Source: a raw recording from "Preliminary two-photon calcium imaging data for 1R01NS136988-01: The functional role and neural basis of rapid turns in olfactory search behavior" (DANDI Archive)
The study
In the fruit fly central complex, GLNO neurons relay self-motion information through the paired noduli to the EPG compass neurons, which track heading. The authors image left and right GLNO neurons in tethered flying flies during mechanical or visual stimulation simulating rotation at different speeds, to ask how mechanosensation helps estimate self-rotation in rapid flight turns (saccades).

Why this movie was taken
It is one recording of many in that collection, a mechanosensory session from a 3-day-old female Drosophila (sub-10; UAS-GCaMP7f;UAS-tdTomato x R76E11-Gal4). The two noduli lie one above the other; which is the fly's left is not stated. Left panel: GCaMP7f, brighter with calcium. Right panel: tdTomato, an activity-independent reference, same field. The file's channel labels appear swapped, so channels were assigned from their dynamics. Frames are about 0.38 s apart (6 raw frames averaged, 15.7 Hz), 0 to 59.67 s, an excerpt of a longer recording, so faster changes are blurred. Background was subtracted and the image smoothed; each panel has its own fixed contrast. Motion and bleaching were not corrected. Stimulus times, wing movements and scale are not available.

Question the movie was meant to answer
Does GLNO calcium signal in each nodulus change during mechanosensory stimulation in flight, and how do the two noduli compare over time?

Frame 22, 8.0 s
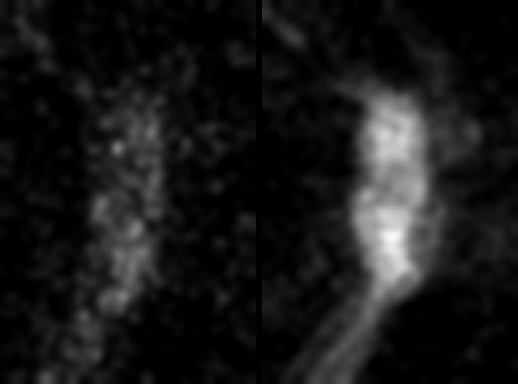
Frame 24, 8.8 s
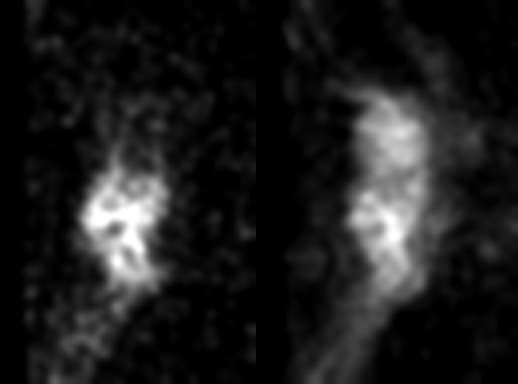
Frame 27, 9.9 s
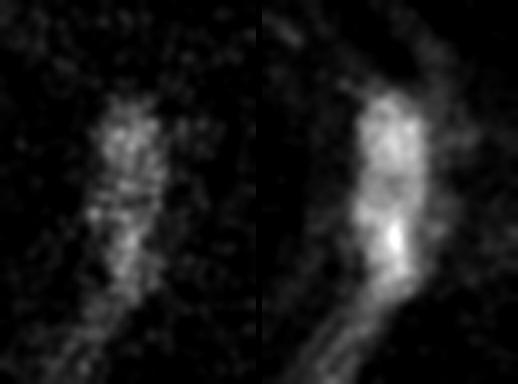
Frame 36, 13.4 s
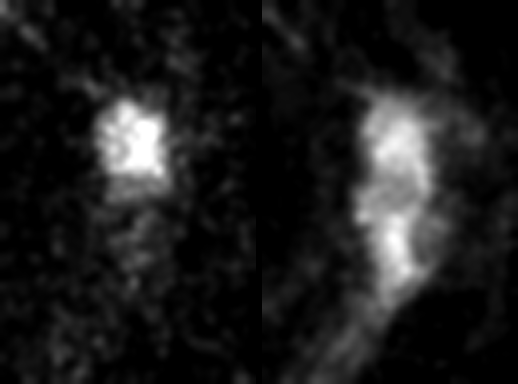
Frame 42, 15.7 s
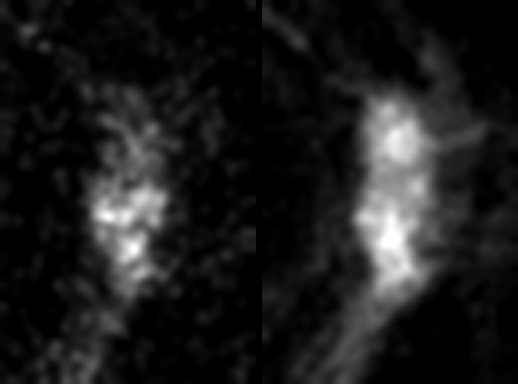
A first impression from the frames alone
Bursts on either side seem to start on a shared beat of about 2.5 s. Pooling the rises and rebounds timed in my notes, regardless of nodulus, gives about 6.1, 8.4, 11.1, 13.4, 15.7, 18.0, 20.7, 23.3, 26.4, 29.1, 31.4, 33.3 and 36.3 s, then 49.0, 51.3, 53.9, 56.2 and 58.5 s. Most gaps are 2.3 to 3.1 s, although the active side looks irregular and some events are weak (23.3 s). Inference: a repeating stimulus with varying direction or speed would give regular timing with irregular sides, and so could an internal saccade rhythm. This may be a clue to the missing stimulus record. Cautions: the onsets were picked by eye, and bursts lasting 1.5 to 2 s space events naturally. There are also misfits: an extra rise at 3.8 s only 1.5 s after 2.3 s, a handover already under way at 32.9 s, and near-silence at 47.4 s. The notes treat each event separately and do not mention this.

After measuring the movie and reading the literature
Evenly spaced bursts, but no proven 2.5-second clock
In one recording the bursts of two turn-sensing brain regions are spaced more evenly than burst length predicts but keep no proven 2.5 s clock; both recordings of this fly instead point to a 4.8 s cycle, possibly the stimulus, which is suggestive in a second fly and not shown in a third.

GLNO neurons send a turn signal to the fly's compass, and in this movie the two noduli trade activity (r = -0.49). The first reader proposed that bursts on either side start on a common beat of about 2.5 s.

The deciding comparison, with stimulus commands and wingbeat, cannot be made, and the clock test that can be made came out against the beat. Onsets hold phase no better than the same intervals shuffled (p = 0.69), as do the reader's own times (p = 0.33). The list also leaves out 13 of 31 automatic onsets. In no other movie (0 of 5) is 2.5 s favoured. The test would miss a clock with 0.5 s jitter.

What stands is evenness. All 18 listed times match a detected onset within 0.5 s. At a moderate threshold the 24 onsets have CV 0.26 against 0.50 in surrogates keeping burst length and left-right exclusion (0 of 500); at a lower threshold the effect is weaker (p = 0.036). One other movie, a visual one, is similarly even.

A longer cycle fits somewhat better. In 3 of 4 mechanosensory movies, from two flies, the summed signal peaks at 4.76-4.80 s. Pooled, the four give 4.78 s, beyond all 1000 surrogates by two methods, also with raw GCaMP or image shifts regressed out. But after scanning all periods only one movie (fly 10's second session) passes both methods; this movie passes one (p = 0.009; 0.27). Without fly 10 the result is p = 0.031 or 0.18. The fourth movie, also mechanosensory, peaks at 6.3 s, which is the period of the two visual movies. So the claim is firm for fly 10, suggestive in a second fly, and not shown in a third; a period set by stimulus type is not established.

Seen: even spacing and a pooled 4.78 s peak. Untested: that the stimulus causes it. A stimulus cycle is my leading reading (about 50%); cycle phase does not align between recordings.

Could processing produce it? Smoothing and background subtraction would not create a seconds-long cycle. Averaging six frames blurs onsets, and a fast signal could alias, since 4.78 s is 12.5 averaged frames; the visual movies, averaged alike, lack it, but their stimulus differs. One-minute excerpts hold only 12-13 cycles and were possibly chosen for activity. tdTomato carries the cycle too, through crosstalk or movement.

The nearest paper opened (PMC5440168) shows turn-related signals of P-EN neurons in the paired noduli of walking flies. What remains new is only GLNO burst timing in flight, chiefly useful for recovering the missing stimulus timing.

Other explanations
1. Burst length, mutual exclusion and listing of selected events, no clock at all: supported by failed phase-lock tests and 13 of 31 onsets omitted; weighed against by low CV and the pooled 4.78 s peak. About 22%.
2. Internal or stimulus-entrained saccade rhythm: wing records missing. A purely internal rhythm would need near-equal periods in two flies; published intervals in free and tethered flight are irregular or heavy-tailed, but those were not GLNO recordings. About 13%.
3. A true 2.4 s half-cycle beat (half of 4.78 s): onset tests nominally low (p = 0.012-0.40), but the second harmonic of the summed signal is not raised in any of 4 mechanosensory movies (ratios 0.1-1.4). About 8%.
4. Motion, averaging or acquisition: motion in movie 44 peaks near 4.76 s (scan p = 0.055) and tdTomato shares 4.78 s (pooled), which could be crosstalk (r = 0.73-0.78 with GCaMP) or movement; regressing out shifts keeps the pooled peak, though tdTomato itself was not regressed out. Aliasing by 6-frame averaging is possible. About 7%.

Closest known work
Nearest: PMC5440168 (passages opened). P-EN neurons imaged in the left and right noduli of walking flies, correlating with turning velocity. Same: paired noduli, left-right turn signals. Differs: P-EN rather than GLNO, walking in darkness, and no burst-timing or stimulus-cycle result in the passages read. What is left as new: only GLNO timing in tethered flight, and a candidate 4.8 s cycle.
PMC9477501 (passages opened): connectome; GLNO neurons provide input to PEN neurons. No activity timing.
PMC1831497 (passages opened): free-flight inter-saccade intervals described as following an inverse square law. Behaviour only.
PMC1865389 (passages opened): tethered-flight torque-spike intervals are heavy-tailed. Behaviour only.
PMC7793622 (abstract only): airflow-tuned neurons of the fan-shaped body; other cells, no rhythm.

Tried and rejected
Onset phase-lock scan 1.2-6 s: no robust common period. A 1.59 s onset peak in movies 40, 44 and 37 (p = 0.000-0.135 by threshold) is absent here (p = 0.36-0.99). Alignment by absolute recording time: mechanosensory lag-0 correlations of the left-right difference -0.42 to 0.36, no common sequence; visual pair 0.49, not significance-tested. Single-frequency periodograms are mostly not significant per movie after scan correction. Left-right difference comb: 44 has 4.84 s (p = 0.003), this movie does not (p = 0.24), and visual movies give 4.16 s rather than 6.3 s. Folding on the cycle repeats between halves in this movie (r = 0.82) and 40 (0.58) but poorly in 44 (0.11) and 37 (0.32). Movie 71's own best summed-signal period is 3.12-3.14 s with autoregressive surrogates. Pooled mechanosensory movies also reach p = 0.021-0.048 at 6.3 s. Background outside the noduli: no 4.78 s peak in mechanosensory movies (p = 1.0), but 6.24 s in visual movies (p = 0.03), so scattered signal or light there is open. My first draft claimed 3 of 3 other mechanosensory movies; a check does not support that. Raw 15.7 Hz data and the rest of the recording were unavailable.

